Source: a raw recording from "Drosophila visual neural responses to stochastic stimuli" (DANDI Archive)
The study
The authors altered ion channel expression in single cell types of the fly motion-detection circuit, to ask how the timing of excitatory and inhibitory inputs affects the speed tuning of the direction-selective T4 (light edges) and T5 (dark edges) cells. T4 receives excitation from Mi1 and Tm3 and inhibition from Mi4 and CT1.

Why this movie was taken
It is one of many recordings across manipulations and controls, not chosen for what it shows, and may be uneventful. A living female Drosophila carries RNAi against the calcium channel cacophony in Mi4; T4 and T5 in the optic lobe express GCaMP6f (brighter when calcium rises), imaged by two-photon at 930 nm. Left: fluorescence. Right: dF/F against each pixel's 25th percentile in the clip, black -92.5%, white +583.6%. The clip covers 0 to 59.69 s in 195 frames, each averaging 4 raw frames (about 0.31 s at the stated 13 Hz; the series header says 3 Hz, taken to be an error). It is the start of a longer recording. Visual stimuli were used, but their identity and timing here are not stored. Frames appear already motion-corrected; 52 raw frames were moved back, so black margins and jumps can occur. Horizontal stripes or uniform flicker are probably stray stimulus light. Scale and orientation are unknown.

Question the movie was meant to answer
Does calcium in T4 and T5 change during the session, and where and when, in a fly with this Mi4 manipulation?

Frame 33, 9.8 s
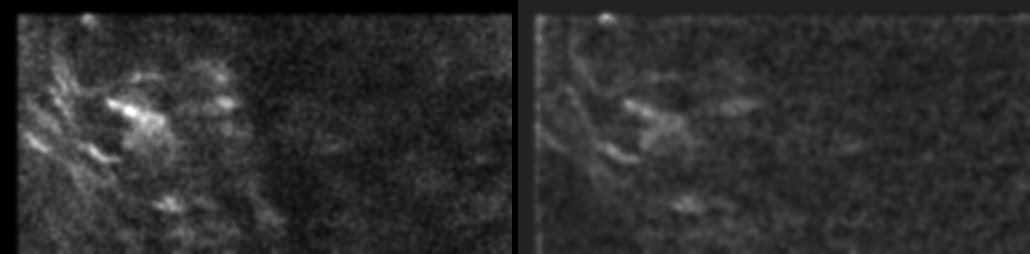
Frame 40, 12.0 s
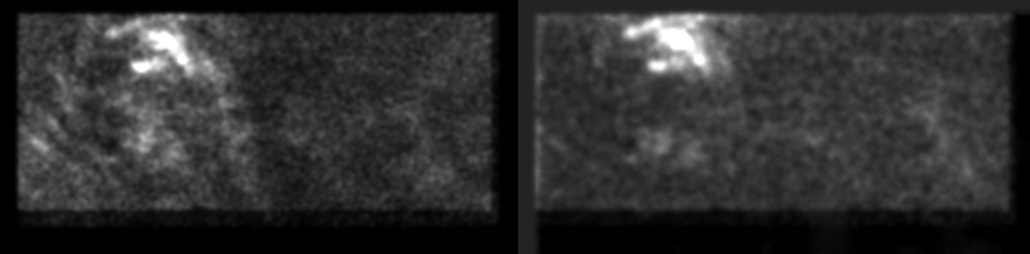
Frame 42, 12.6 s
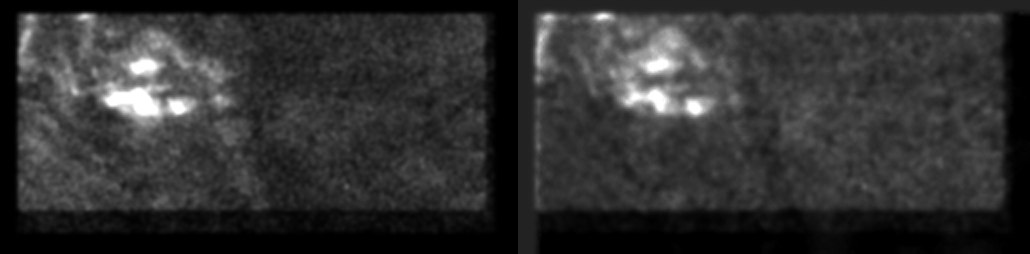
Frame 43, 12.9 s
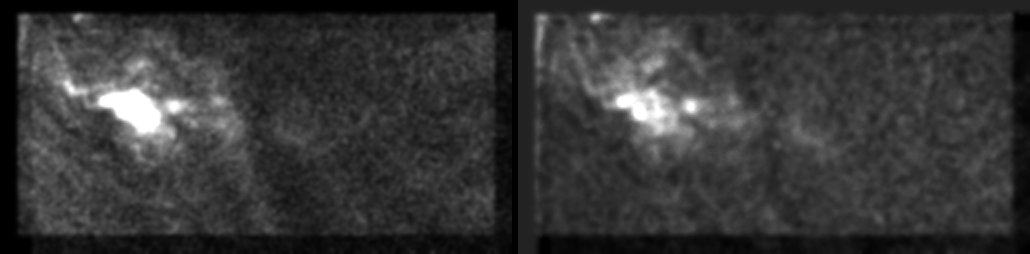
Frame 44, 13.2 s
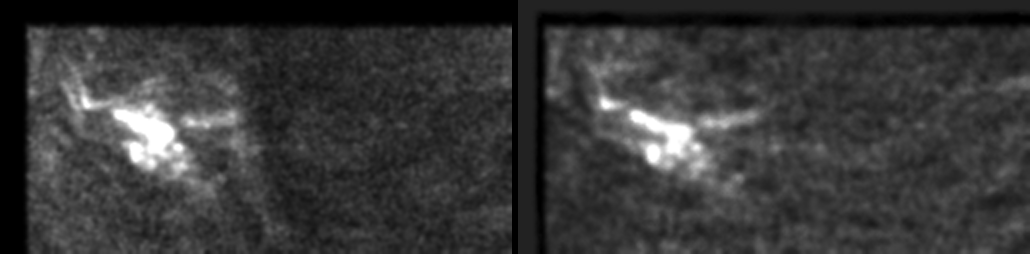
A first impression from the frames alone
Hooked neurites lead the wave for one sweep direction and follow it for the other, but only when light rises. Frames: the hooked neurites brighten at about 8.9-10.2 s, some 2-3 s before the inner-row wave (12.0-14.5 s). They brighten again at about 36.3-37.5 s, after the oppositely directed border wave (32.9-35.1 s), and at 58.5-59.7 s when the light rises once more. They are not evident around the two falling-light waves. The first wave also falls late in its light ramp (about 8-13 s) and the border wave early in its ramp (about 33-38 s). Established: T4/T5 are retinotopic, and T4 prefers brightening. Inference: one edge crosses the screen both ways, and the hook samples a point beyond the near end of the row. It would then be reached first one way and last the other. Such a process would respond to rising light in both directions, so it may be a T4 dendrite, a cell tuned to an orthogonal direction, or a weakly direction-selective cell. The last is the outcome most relevant to weakened Mi4 inhibition, since null-direction responses are where lost inhibition should show.

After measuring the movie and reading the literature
Hooked fibre responds to light moving either way
In one fly, a small hooked fibre outside the main motion layers lit up in both of two brightenings, in which a bright edge probably swept one way and then back, and in neither dimming, but the hook seems to hold at least two overlapping fibres, so no single cell has been shown to lack a direction preference.

Two needed tests are missing: later stimulus cycles, which are not in this 60 s excerpt, and a control strand with enough signal. A third, whether the hook's whole trace in the second sweep is the reverse of the first, came out against the claim (r 0.25 at the expected constant; an unmirrored lag fits better).

Six recordings share, more or less clearly, a light cycle of brightening and dimming. In the main fly, neighbouring lobula-plate layers light up in travelling waves of opposite order. Paired peak times sum to 47.1-47.6 s for light at 13 of 13 positions, as if an edge crossed the screen and returned. That sweep is inferred.

The hooked fibre lies outside these layers. It brightened in 2 of 2 full brightenings and at the start of a third, and showed no hook-shaped response in either dimming. Its early pattern returns late in the second brightening and early in the third (r 0.65 and 0.73), also after allowing for resting anatomy (0.85 and 0.87). Peak times of 10.2 and 36.9 s sum to 47.1 s, as the layers predict.

The hook does not simply lead one wave and follow the other. It also peaks at 13.8, 32.9 and 34.8 s, during the waves, with another brightness pattern, and 34.8 s has no mirror partner. Of five both-way patches in the bundle, only two sum to within 0.6 s of the layers.

The likeliest reading is an unresolved bundle of T4 neurites of different preferred directions. T4 cells come in four direction subtypes per column, and chiasm bundles mix columns. This is inference: neither cell identity nor fibre number was tested. A both-way response outside the layers also occurs in one Mi1-slowpoke fly (2 patches), and in none of the other four movies, where it could not be properly tested.

Could processing have produced it? Surround subtraction and realignment make display or drift artefacts unlikely. But averaging four raw frames (0.31 s), frame shifts of up to 17 displayed pixels, smoothing and optical depth could merge neighbouring fibres into one apparently non-directional hook. This is the reading preferred here. The excerpt also limits the timing claim to one pair of sweeps.

Weakened inhibition from Mi4 is not excluded for the bend, since blocking another inhibitory cell raises T4 null responses, and one layer here has the lowest direction index of ten measured (0.57). But one hook in one of three Mi4 flies, without a usable control, gives it little weight. The source paper could not be read.

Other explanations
(a) One T4 neurite tuned to the orthogonal direction, moderate responses both ways: about 18%. For: one bend pattern, low direction index. Against: large peaks; no orthogonal stimulus identifiable, so untested.
(b) One T4 neurite with weakened null suppression after Mi4 loss: about 5%. For: genotype; low direction index. Against: this fly's layers remain directional (indices 0.74 and -0.57, against 0.73-0.86 in absolute value in four other movies; pixels were selected for direction, so partly circular). The -0.57 layer is the lowest of the ten values, which goes slightly in this rival's favour. Both-way patches also occur without Mi4 manipulation (1 fly).
(c) T4 dendrites, all subtypes intermingled: about 10%. For: could explain the Mi1 fly's rim. Against: thin fibre, not a band.
(d) Artefact: about 3%. Against: surround subtracted, frames realigned, three epochs, nothing hook-shaped in dimmings.
(e) Other or undetermined: about 4%.

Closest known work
Nearest opened: PMC7069908, review. T4 responds to ON and T5 to OFF edges, with four direction subtypes per column. Same: ON-only, opposed layers. Differs: no neurite bundle.
PMC6797552 (opened): EM of the second chiasm; bundles carry T4 cell-body fibres and several columns. Same: allows unresolved mixtures. Differs: anatomy only.
PMC13211874 (opened): ON and OFF edges in four directions open T4/T5 recordings; blocking C3 raises T4 null responses. Differs: terminals, other cells.
PMC4978522, PMC5582866 (opened): null suppression in T4/T5 of unmanipulated circuits. PMC5047565 (opened): direction maps of terminals.
PMC9474608: not openable.
Left as new: only one example of a both-way ON response in a fibre outside the layers of one Mi4-cac fly.

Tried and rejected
Whole-hook mirror test: negative (best r 0.53 at 44.6 s; 0.25 at 47.1; forward lag 0.73 at 27.8 s). Two- and three-factor unmixing did not rescue it: mirror 0.05-0.40 and -0.02 to 0.59 at 47.3 s, forward lag up to 0.83. A single broad pulse fits any free lag, so trace shape does not decide. Strand A mirrors at 46.9 s (r 0.79); strand B at 46.6 (0.70) but fits a 27.5 s forward lag better (0.87).
Layer-interface both-way patches in the Mi1 fly are layer mixing and were not counted. The hook mask included one stray 8 px patch besides the 223 px hook; the checks in a check used the hook alone.
Control and Mi4 strands: no usable signal, although the same measure found 9.6% both-way pixels in the main bundle.

